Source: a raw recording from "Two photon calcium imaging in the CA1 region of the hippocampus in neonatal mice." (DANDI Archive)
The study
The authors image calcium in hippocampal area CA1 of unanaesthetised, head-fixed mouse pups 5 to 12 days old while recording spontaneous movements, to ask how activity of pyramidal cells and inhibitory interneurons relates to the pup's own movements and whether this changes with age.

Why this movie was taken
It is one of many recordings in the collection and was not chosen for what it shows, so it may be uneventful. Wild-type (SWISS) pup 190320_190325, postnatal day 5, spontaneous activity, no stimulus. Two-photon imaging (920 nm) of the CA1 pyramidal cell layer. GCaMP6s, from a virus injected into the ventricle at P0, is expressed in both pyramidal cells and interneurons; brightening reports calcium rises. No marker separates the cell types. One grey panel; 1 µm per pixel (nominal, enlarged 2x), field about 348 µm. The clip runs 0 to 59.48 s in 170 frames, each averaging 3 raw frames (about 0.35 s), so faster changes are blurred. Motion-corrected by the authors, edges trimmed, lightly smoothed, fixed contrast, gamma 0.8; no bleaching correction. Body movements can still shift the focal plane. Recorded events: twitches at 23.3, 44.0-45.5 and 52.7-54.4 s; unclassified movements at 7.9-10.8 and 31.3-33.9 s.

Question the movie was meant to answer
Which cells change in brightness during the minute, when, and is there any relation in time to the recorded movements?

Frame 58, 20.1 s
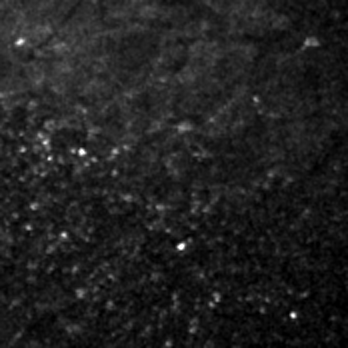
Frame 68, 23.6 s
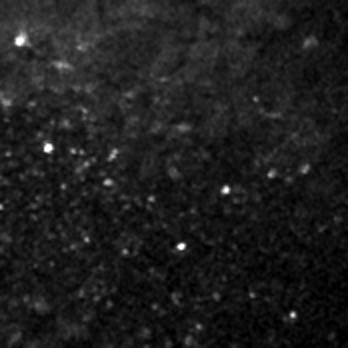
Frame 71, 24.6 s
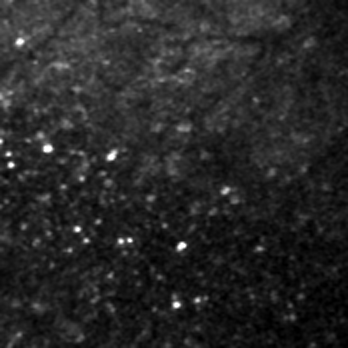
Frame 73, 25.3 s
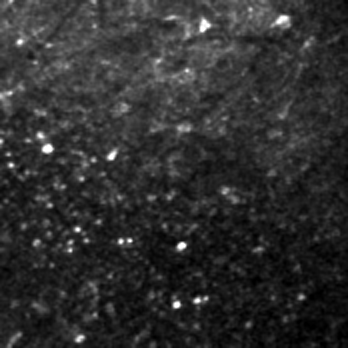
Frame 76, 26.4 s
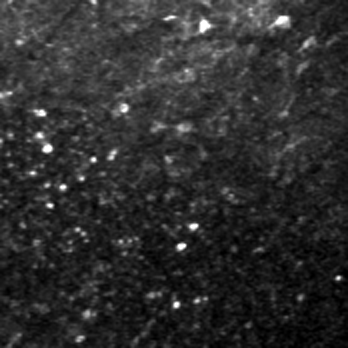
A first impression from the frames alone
The largest wave follows the previous one after the shortest interval. Seen: the movement-free wave peaks near 20.1 s. Only about 5-6 s later the neuropil reaches about twice its quiet level, the highest of the minute. The other waves follow their predecessors by roughly 8-12 s and reach only about 1.3-1.5 times the quiet level. Established: in many immature networks a population burst is followed by synaptic depression or refractoriness, so early bursts tend to be smaller. Inference: the first wave may have left CA1 primed (residual calcium, raised excitability, depolarising GABA), so that a brief twitch or shared drive recruited far more tissue. Alternatively, this twitch was stronger. It is one event, and a plane shift at 23.6-23.9 s may add a little.

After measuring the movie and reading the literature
A big burst after a short gap
In one minute of a newborn mouse's hippocampus the largest calcium burst came soonest after the burst before it, but in none of five other recordings did the largest burst follow the shortest gap, so the short gap is most likely coincidence.

What cannot be tested comes first. Twitch strength was not recorded, no calcium-independent image shows the plane, and CA1's inputs were not imaged. Why this wave was large is therefore open.

The observation is real. The largest of five waves with a known gap peaks at 25.7 s, 5.6 s after a weaker wave for which no movement is recorded; the other gaps are 8.1-12.3 s. Only an upper-right patch doubles (2.05 times quiet); other regions reach 1.37-1.76. The rise starts 0.6-1 s after a twitch and peaks at 2.4 s, within the 1.7-2.8 s of 4 of 4 other twitches recorded for this pup. A tiny plane change at frame 69 is plausible, but brightness returns to within about 3% and the decay (tau about 1.9 s) is calcium-like. A brief axial shift during the wave itself remains possible. The interval is fragile: with stricter detection the first wave drops out and the gap becomes the longest.

Does a short gap go with a large wave? The largest wave follows the shortest gap in 1 of 6 movies, and chance would give at least one with probability 0.79. Over 30 waves r=+0.19, p=0.39. At five thresholds (24-34 waves) r lies between 0.00 and +0.30, none significant. A proportional relation would have been found with power 0.95, a half-strength one only 0.47.

Three measurements go the other way. In this pup alone r=-0.60 (n=9, p=0.12), though it disappears at three of five thresholds. Three of eight waves with gaps under 7 s are at least twice their movie's median, two of them in one P8 movie. And the opposite rule, larger waves after longer gaps, is not established either (p=0.07 at best).

Did the first wave prime the same tissue? The patch that doubled had risen only 0.12 at 20.1 s, which speaks against local priming. Cell overlap does not decide it: my first map comparison was biased by decaying signal, and after correction the two maps correlate weakly (0.22), with 7 shared spots against 11.2 expected (P=0.07). Most wave pairs share spots at about chance. Priming in an unseen input region is untested.

The source paper already describes recurrent bursts at P5-6 and activation after movement. The nearest interval result opened, a CA1 model, predicts larger bursts after longer silence (PMC9762703); preterm EEG shows reduced responses just after activity (PMC13449929).

Conclusion, about 72%: an ordinary movement-associated burst, large for unknown reasons, that happened to follow soon after another. This covers six one-minute movies from five pups and no wider group.

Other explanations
1. Priming by the 20.1 s wave (residual calcium, raised excitability, depolarising GABA). For: the sequence; the unstable r=-0.60 in this pup; 3 of 8 short-gap waves are large. Against: no negative relation across six movies at any threshold; the most enhanced patch barely took part in the first wave. Spot overlap does not decide it: 7 shared, 11.2 expected (P=0.07, one of 15 pairs, uncorrected), but most wave pairs share about what chance gives. About 12%.

2. Stronger or different drive with this twitch. For: bright cells and neuropil at upper right rise mainly in this wave. Against: nothing direct; but twitch strength is not recorded, and this pup's single twitches in rec_15974704 gave small waves (0.12, 0.24). It is a possible cause of the size inside the best explanation, not separable from it here, so no separate probability is given.

3. Refocusing at 23.6-23.9 s. For: 0.3 px step and template swap; the top-right cell changes shape over frames 69-72. Against: brightness returns to within about 3%, with a smooth 2 s rise and calcium-like decay. A transient axial shift during the wave cannot be ruled out without a reference. Under 5% as main cause.

4. Summation on undecayed fluorescence. Against: pre-wave level about 0.1 above baseline; decay-corrected rise 0.54, next largest 0.26. Under 2%.

5. Depression or refractoriness as a general rule (longer gap, larger wave). For: r up to +0.37 without the main movie. Against: p=0.07 at best, +0.11 at other thresholds, and this wave contradicts it. Not established; about 10% as a rule in these movies, and it would not explain this wave.

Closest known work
Nearest opened: PMC9762703 (opened). Two-photon imaging of neonatal mouse CA1 plus a network model. In the model burst size depends on inter-pulse interval: longer silence gives a larger burst through recovery from synaptic depression, with a refractory period; a shorter interval can favour a transition to the active state. Same question; differs in that the relation is simulated, concerns the second postnatal week and acts over about 1-4 s. Left as new here: nothing established, only one contrary-looking event.

PMC9363116 (opened, source): same data type and movement-linked bursts; no size-by-interval test found.

PMC13449929 (opened, passages): in 35 preterm infants, touch-evoked EEG responses are smaller when similar activity occurred in the preceding 3 s, weaker or absent at 6-3 s. Opposite direction to priming; cortex, human, EEG.

PMC5487389 (opened, passages): bursts in P4-8 rat CA3 slices are followed by an afterhyperpolarisation with its trough about 0.7 s after the peak; in vitro, far shorter than 5 s.

PMC10217913 (opened, passages): skin stimulation in P5-6 rats evokes early sharp waves in about a third of trials; stimuli 10-20 s apart, no interval analysis seen.

PMC2098868 (not opened, abstract opening only): model of retinal waves with activity-dependent refractory periods; other tissue.

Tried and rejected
- Withdrawn: my earlier claim that the two waves used largely different tissue. The near-zero map correlation (0.10 coarse, 0.04 fine) came partly from subtracting a baseline still holding the first wave's decaying signal. With a decay-corrected base it is 0.22 and 0.18. The 25.7 s wave is still less like the 20.1 s wave than like the others (0.40-0.55 coarse), and one fixed-base version gives 0.27. Onset-based spot overlap is 7 against 11.2 expected (P=0.07); 25.7 v 46.5 s is lower still (9 v 14.7, P=0.03). So low overlap is not special to the pair.
- Interval rule: ranks, permutation and five thresholds: none found.
- Spot detectors separate waves from quiet: 2 of 215 in a quiet window against 35 and 69; 4 of 216 against 35 and 69.
- P8 traces (rec_15974728, rec_15974688) are ragged with strong movement and weigh less; the two 4.3 s counter-cases are in one of them.
- Projection, averaging, excerpting: there is no projection. Three-frame averaging (0.35 s) cannot create a 2 s wave or change intervals of 5 s or more, but blurs onset and could hide sub-second movement. Fixed contrast and gamma were inverted before measuring; the detector offset is unknown, so F/F0 is approximate. The one-minute excerpt matters most: it gives few intervals per movie and cuts off the first wave.

